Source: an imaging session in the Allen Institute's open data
# Cells that fire between pictures, and cells that need the eye in one place

In one running mouse, many of the busiest excitatory cells of the lateral visual area fired between pictures rather than during them. Pictures suppressed them, the grey gaps released them, and a missing picture let them climb to two or three times their usual grey-screen activity. Most of them did this mainly while the animal ran.

In neighbouring primary visual cortex, most cells seemed to answer their favourite picture only now and then. Part of that unreliability came from the eye. A shift of gaze of a few degrees switched one set of cells off and another on, while the lateral area kept a steadier description of the same picture.

## The circuit and the experiment

Primary visual cortex (V1) receives the retina's signal through the thalamus. The lateromedial area (LM) is one of its main targets, and its cells generally pool over larger patches of the visual field. In both areas, inhibitory interneurons and inputs related to movement and arousal shape what excitatory cells do.

Excitatory cells in an adult female mouse carried the calcium indicator GCaMP6f and were imaged about 11 times a second. There were 191 in V1 at 280 µm depth, 102 in "upper LM" at 281 µm, and 27 in "deep LM" at 377 µm. Judged by depth alone, the first two lie around layer 4 and the third probably in layer 5. Activity here means calcium events, which mostly reflect bursts of spikes. The neuropil, the mesh of axons and dendrites around the cells, gives a second, pooled signal.

The mouse had been trained to lick when a repeating picture changed. On this day she watched with the reward spout withdrawn, and the eight photographs were fairly new to her, seen in only two earlier sessions. For an hour they flashed for 250 ms, separated by 500 ms of grey. The picture changed 355 times, and 190 flashes were omitted. Five minutes of grey came before and after, and a 30-second film played ten times at the end. She ran during 59% of flashes, typically at 46 cm/s, and stood still during 31%.

The ordinary result was present. Sixty percent of the cells were selectively excited by pictures, and about half of these "picture cells" responded strongly to just one. The whole population identified the picture on 84% of held-out flashes, where chance is 12.5%.

## A busy minority in LM fills the gaps

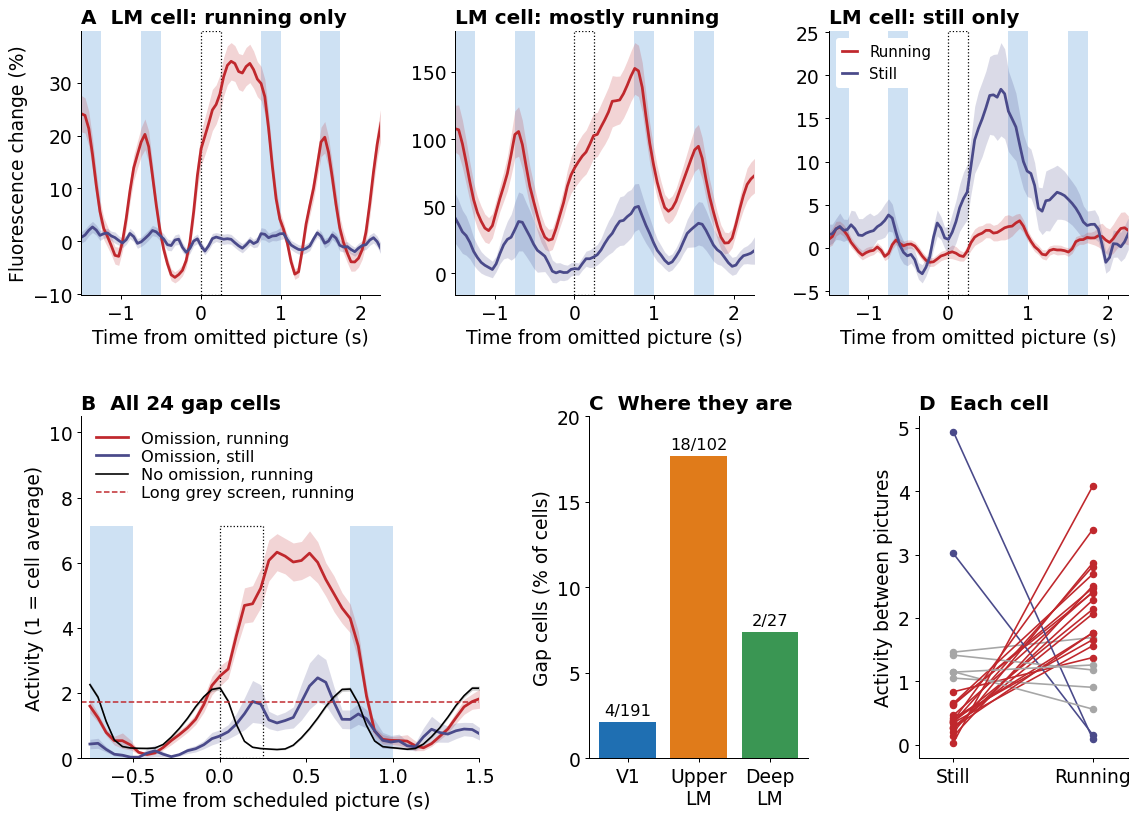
Twenty-four cells, a few of which may be pieces of dendrite, were reliably more active when a picture was omitted than when it appeared. In the figure, pale blue bands mark pictures and the dotted box marks the missing one. These "gap cells" made up 18% of upper LM, against 2% of V1 and 2 of the 27 deep LM cells. The difference held among active cells alone: of those with more than three events a minute, 15 of 47 in upper LM were gap cells, and 3 of 51 in V1.

The typical gap cell produced six or seven events a minute, against 1.9 for all other cells. The 18 in upper LM supplied 44% of that population's events during the hour of pictures.

During running, a picture pushed them down to a fifth of their level on the long grey screen. Suppression was nearly complete within about 150 ms. They began to recover roughly 200 ms after the picture went off and were still climbing when the next one cut them down. When that picture failed to come, the climb continued, reaching a plateau about 300 ms after the missed onset.

Omissions did more than restore the resting level. The median cell reached 3.2 times its activity on the long grey screen, with the mouse running in both cases, and 22 of the 24 overshot. The busiest gap cells overshot less, typically by twofold or a little under. Cells chosen only for their behaviour in ordinary gaps overshot by a factor of 2.9. The signal was the cells' own, because their raw fluorescence rose while the surrounding neuropil stayed nearly flat.

The overshoot could be read as surprise, but little else supports that. The rise began before the picture was due. Averaged over the group, its size did not depend on the time since the last omission, on how often the picture had repeated, or on which picture was missing. Individual cells did care what they had just seen. In 18 of the 24, activity in ordinary gaps depended on the preceding picture, and in about a quarter this lasted into omissions.

A visual after-effect, such as a rebound from inhibition, is the simpler guess: each flash suppresses the cell, the cell springs back past its baseline, and an omission leaves time to see more of the rebound. With only one flash rhythm, rebound and a learned sense of timing cannot be fully separated.

Nor was a blank screen their best stimulus. About half of the gap cells responded more strongly at some moment of the film than they did to an omission. Many may be ordinary selective cells that these eight pictures happened to inhibit.

Spike recordings in this task likewise found that visual cortical cells ramp through omissions without a break at the expected moment (Science Advances, 2025, PMC12094227). Earlier imaging found such ramps mainly in VIP interneurons, a class that inhibits other inhibitory cells. There they accompanied highly familiar pictures and were rare in upper-layer excitatory cells (eLife, 2020, PMC7043888). Here they were common in one excitatory population, with pictures only in their third session.

## Running selects which gap cells speak

Between pictures, the median gap cell was 4.3 times more active during running than during stillness. Seventeen of the 24 were significantly enhanced (red in panel D), and some were practically silent unless the mouse ran. Two LM cells (blue) did the reverse, filling the gaps only while she stood still. Running gave more omissions to examine, but with equal numbers from each state it still revealed about 13 gap cells against 5.

Picture cells changed less. Running multiplied their median response by 1.9 in V1 and by only 1.1 in upper LM. Differences in gaze between the two states hid part of the gain: with the eye in the same place, it was about threefold in V1 and 1.5- to 1.8-fold in upper LM. Across all three populations, 64 picture cells were enhanced and 26 weakened. In upper LM, running favoured gap cells over picture cells, and so shifted activity toward the moments when the screen was blank.

Arousal probably accounts for part of this. At matched pupil size the gap cells' running advantage shrank to 2.4-fold, whereas at matched eye position it stayed at 4.0-fold. Yet these cells did not fluctuate as a unit. During running, the typical gap cell in upper LM gave a detectable event in only about one gap in twenty, and the typical pair was almost uncorrelated from one gap to the next (correlation 0.01). They shared a schedule and a preferred state, but fired largely independently.

VIP interneurons are known to be active during locomotion and suppressed by high contrast (eLife, 2020, PMC7591255), so they could be releasing gap cells from inhibition. That is a guess, since no interneurons were identified here, and with new pictures VIP cells tend to fire during the flash rather than the gap (PMC7043888). It would also leave the two stillness cells unexplained.

## A few degrees of gaze change the V1 cast

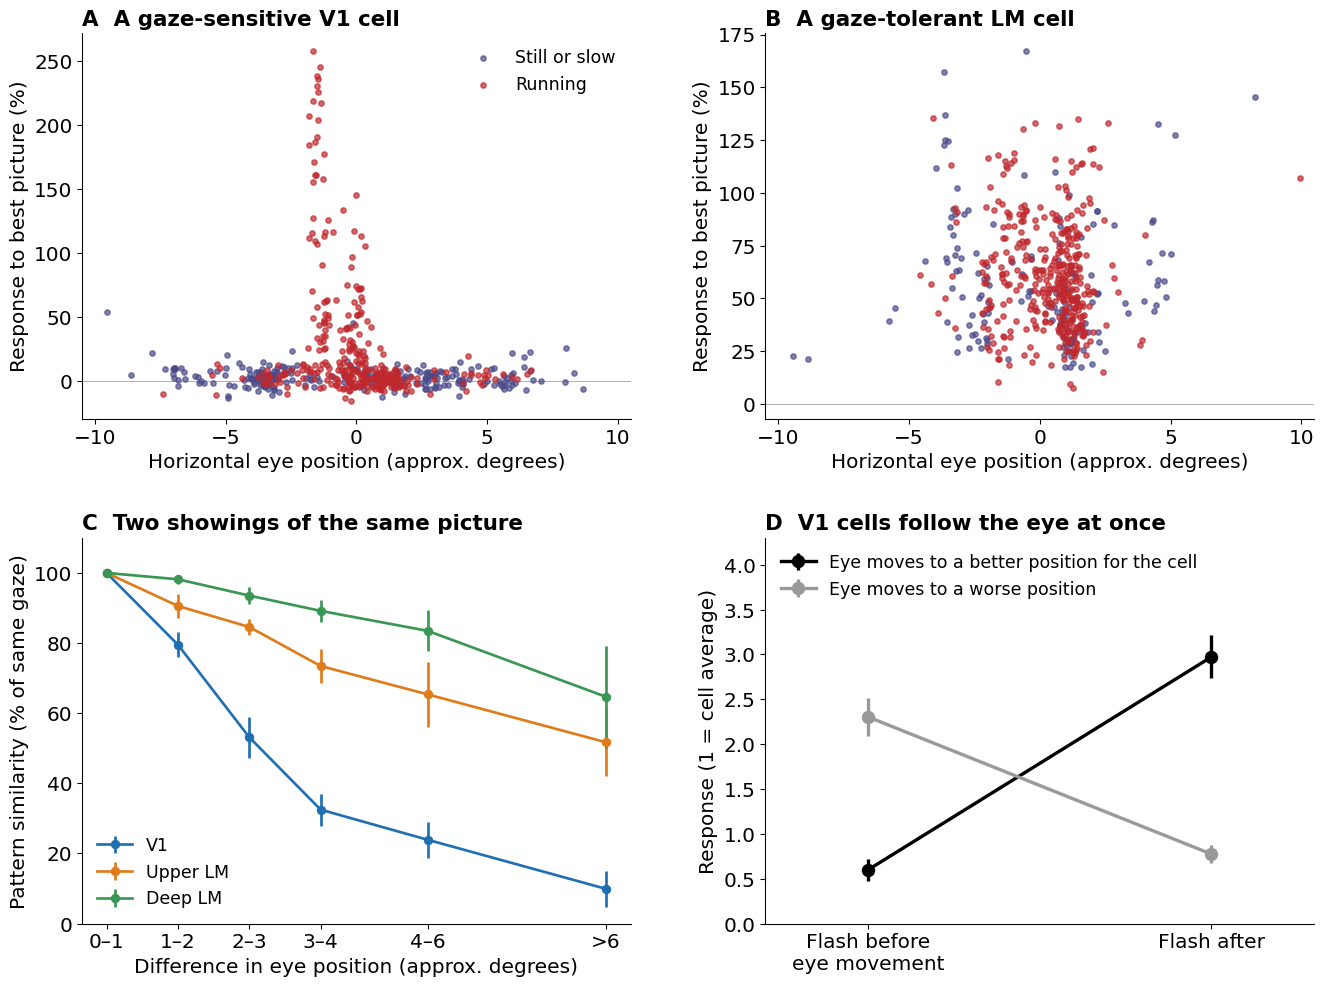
The median V1 picture cell gave a detectable event on only 6% of flashes of its best picture. The mouse's head was fixed, but her eye wandered horizontally over roughly 10 degrees. These angles are estimated from the size of the eye, and their scale is uncalibrated.

For 74 of the 119 V1 picture cells, eye position improved the prediction of held-out responses beyond what running, pupil size, brain movement, repetition and elapsed time provided. These cells responded on 28% of flashes when the eye was within a degree of their best position, and on 3% when it was more than three degrees away. Panel A shows a sharp example, with one dot for each flash.

The switch was immediate. On 279 occasions the eye moved about two degrees or more between successive flashes of the same picture. V1 cells for which the new position was better, judged from other trials, went from 0.6 to 3.0 times their average response. Cells for which it was worse fell from 2.3 to 0.8. A general jolt of arousal, or slow drift of the tissue, would not sort cells in this way.

A cell's best eye position also depended on the picture. Among 68 gaze-sensitive cells from both areas that answered at least two pictures, the preference for eye position repeated well for the same picture (correlation 0.63) and poorly across pictures (0.17). This points to a plain optical cause. Moving the eye slides a different piece of the photograph into the cell's receptive field, the small region it sees. A preprint on marmoset V1 reaches a similar conclusion for tiny fixational movements (PMC13738441).

Gaze leaves much unexplained. It accounted for an average of 6% of the flash-to-flash variance in V1 picture cells, about 2% in the median cell and 50% in the best case. Running, however, accounted for an average of about 1%.

## LM holds the picture steadier

Two separate showings of a picture evoked only loosely similar patterns across V1 cells, even with the eye in the same place (correlation 0.14 during running). With gaze four to six degrees apart, just 24% of that similarity remained. Upper LM started higher, at 0.29, and kept 65%. The small deep LM sample kept 83%. Time mattered much less than gaze: at a fixed eye position, V1 patterns more than 20 minutes apart lost only about a fifth of their similarity.

LM was not indifferent to the eye. Gaze measurably affected 40 to 50% of picture cells in upper LM and a few in deep LM. Some of LM's advantage also came from having more dependable cells. Among cells matched for how often they responded, upper LM's lead over V1 halved, to about 20 percentage points.

The likely mechanism is pooling. An LM cell that sums V1 cells with neighbouring receptive fields keeps receiving input as the eye passes the picture from one to the next. Tolerance to position is a standard expectation for higher visual areas, and here the mouse's own eye movements exposed it. Receptive fields were not mapped, however, and the imaged patches may have faced parts of the pictures with different amounts of fine detail.

## One flash adapts the cells, and recovery takes many seconds

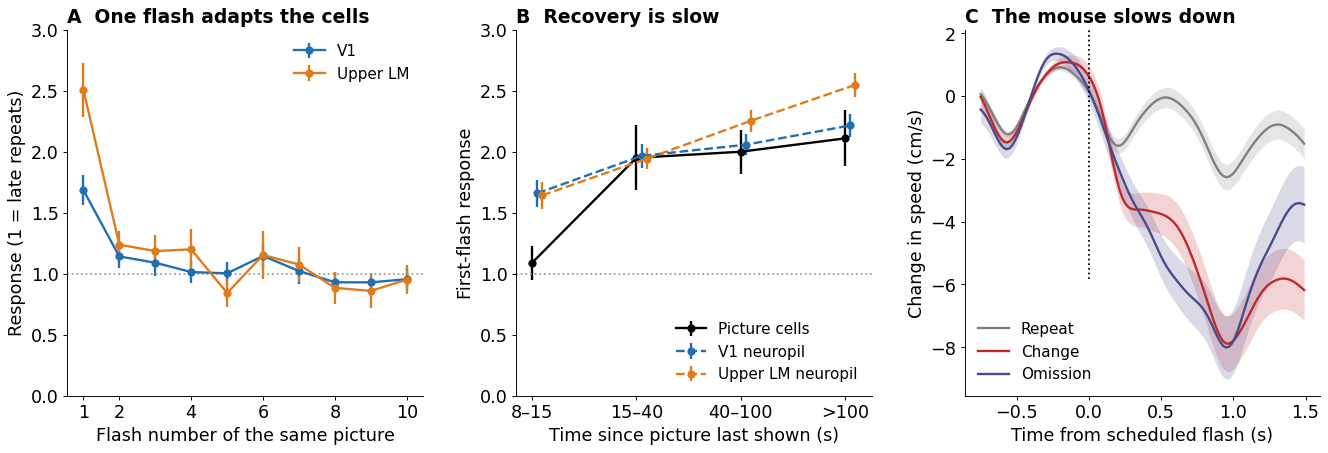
The first flash after a change drove V1 picture cells 1.7 times as strongly as late repeats, and upper LM cells 2.5 times as strongly. By the second flash these ratios had already dropped to 1.1 and 1.2. An omission, which lengthened the grey interval to 1.25 seconds, raised the next response by about a third.

The loss outlasted an entire run of another picture. On 46 changes, the incoming picture had last been seen only 8 to 15 seconds earlier. Its cells then gave just 1.1 times their late-repeat response, although the screen had plainly changed. After longer absences they gave about twice that response, however long the outgoing picture had been repeating. The cells' fluorescence showed a milder version of the same contrast, 1.3 against 1.9.

The neuropil revealed a still longer memory. In upper LM, its first-flash response grew from 1.6 times the late-repeat level after the shortest absences to about 2.5 times after more than 100 seconds. In V1 it grew from 1.7 to 2.2. The dependence on absence survived allowing for picture identity, the preceding picture, running, pupil size and time in the session. In the cell bodies, further recovery beyond 15 seconds was too weak to establish.

Much of the apparent "change signal" in these cells therefore reflects how long their own picture has been away. Depression of the synapses that carry that picture, with fast and slow stages of recovery, would produce this. Inhibition that builds against a recent picture could do the same.

The mouse still reacted to the sequence. When running at a little over 40 cm/s, she slowed by 6.6 cm/s after a change and 5.8 cm/s after an omission, against 1.6 cm/s after a late repeat. Her reaction to changes halved between the start and end of the hour. The size of the picture cells' response did not predict how much she slowed (correlation −0.01). Gap cells responded somewhat more to omissions that slowed her, but they still reached 2.5 times their grey-screen activity when she kept her pace, so they did not need the braking.

## Cells keep their own delays, and LM peaks before V1

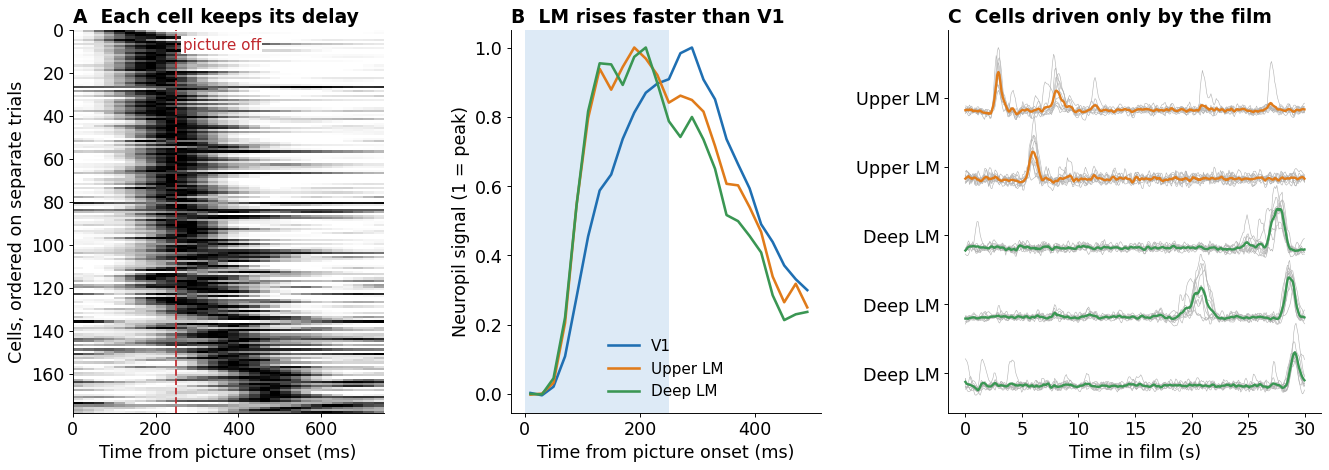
Picture cells responded in a stable order. Among 179 with enough responses to time, the middle 80% had typical first events between 170 and 410 ms after picture onset. A cell's delay in one half of the trials predicted its delay in the other half (correlation 0.86), and repetition did not measurably shift it. About a quarter typically began after 300 ms, when the picture had already gone. Because even fast cells took about 170 ms, many of these may be slow answers to the picture itself. The latest tenth, which switched on at around 400 ms, probably respond to its disappearance. Together with the gap cells, they keep some part of the excitatory population active throughout the flash cycle.

The two areas started together but did not peak together. The neuropil began to rise at about 60 to 70 ms in all three populations. During running it reached half of its own peak at 87 ms at both LM depths, but at 117 ms in V1, where it went on climbing after LM had levelled off. LM also led during stillness. Cell bodies leaned the same way, with median delays of 230 ms in upper LM and 251 ms in V1.

This does not show that signals reach LM first. Calcium accumulates, so a sustained response peaks later than a brief one that starts at the same moment. LM may simply respond in a sharper burst, driven by the earliest V1 spikes or by its own thalamic input.

## Most unresponsive cells were waiting for something else

Roughly a tenth of the cells, at most 45, showed no detectable relation to the eight pictures or their rhythm. The exact count depends on how faint a relation is accepted. The film drove about two-thirds of them repeatably, some at just one or two moments in its 30 seconds. Panel C shows five of the most reliable, with single showings in grey. These cells were several times more active during the film than during the pictures, compared with 1.3 times for picture cells. Narrow selectivity, perhaps for motion, is the likely reason for their earlier silence.

No more than 17 cells, 5% of the total, followed nothing that was shown. They still produced about one event a minute. Cells that never fire are hard to see with this method, so the truly silent share of the tissue could be larger.

## What this session suggests

In this mouse, the same photograph met a different circuit from one flash to the next. Eye position helped choose among V1 cells, recent history set the strength of the response, and running, with the arousal that accompanies it, largely determined which LM cells filled the pause that followed.

These are observations from one animal on one day, with one patch of tissue at each site. Cell bodies in upper LM were about a third larger in area than those at the same depth in V1 and may already belong to layer 5, so differences attributed to area may partly be differences of layer or cell type. Whether gap cells form a lasting class of excitatory neuron, and whether their overshoot would move if the flashes came at another rhythm, remain open.

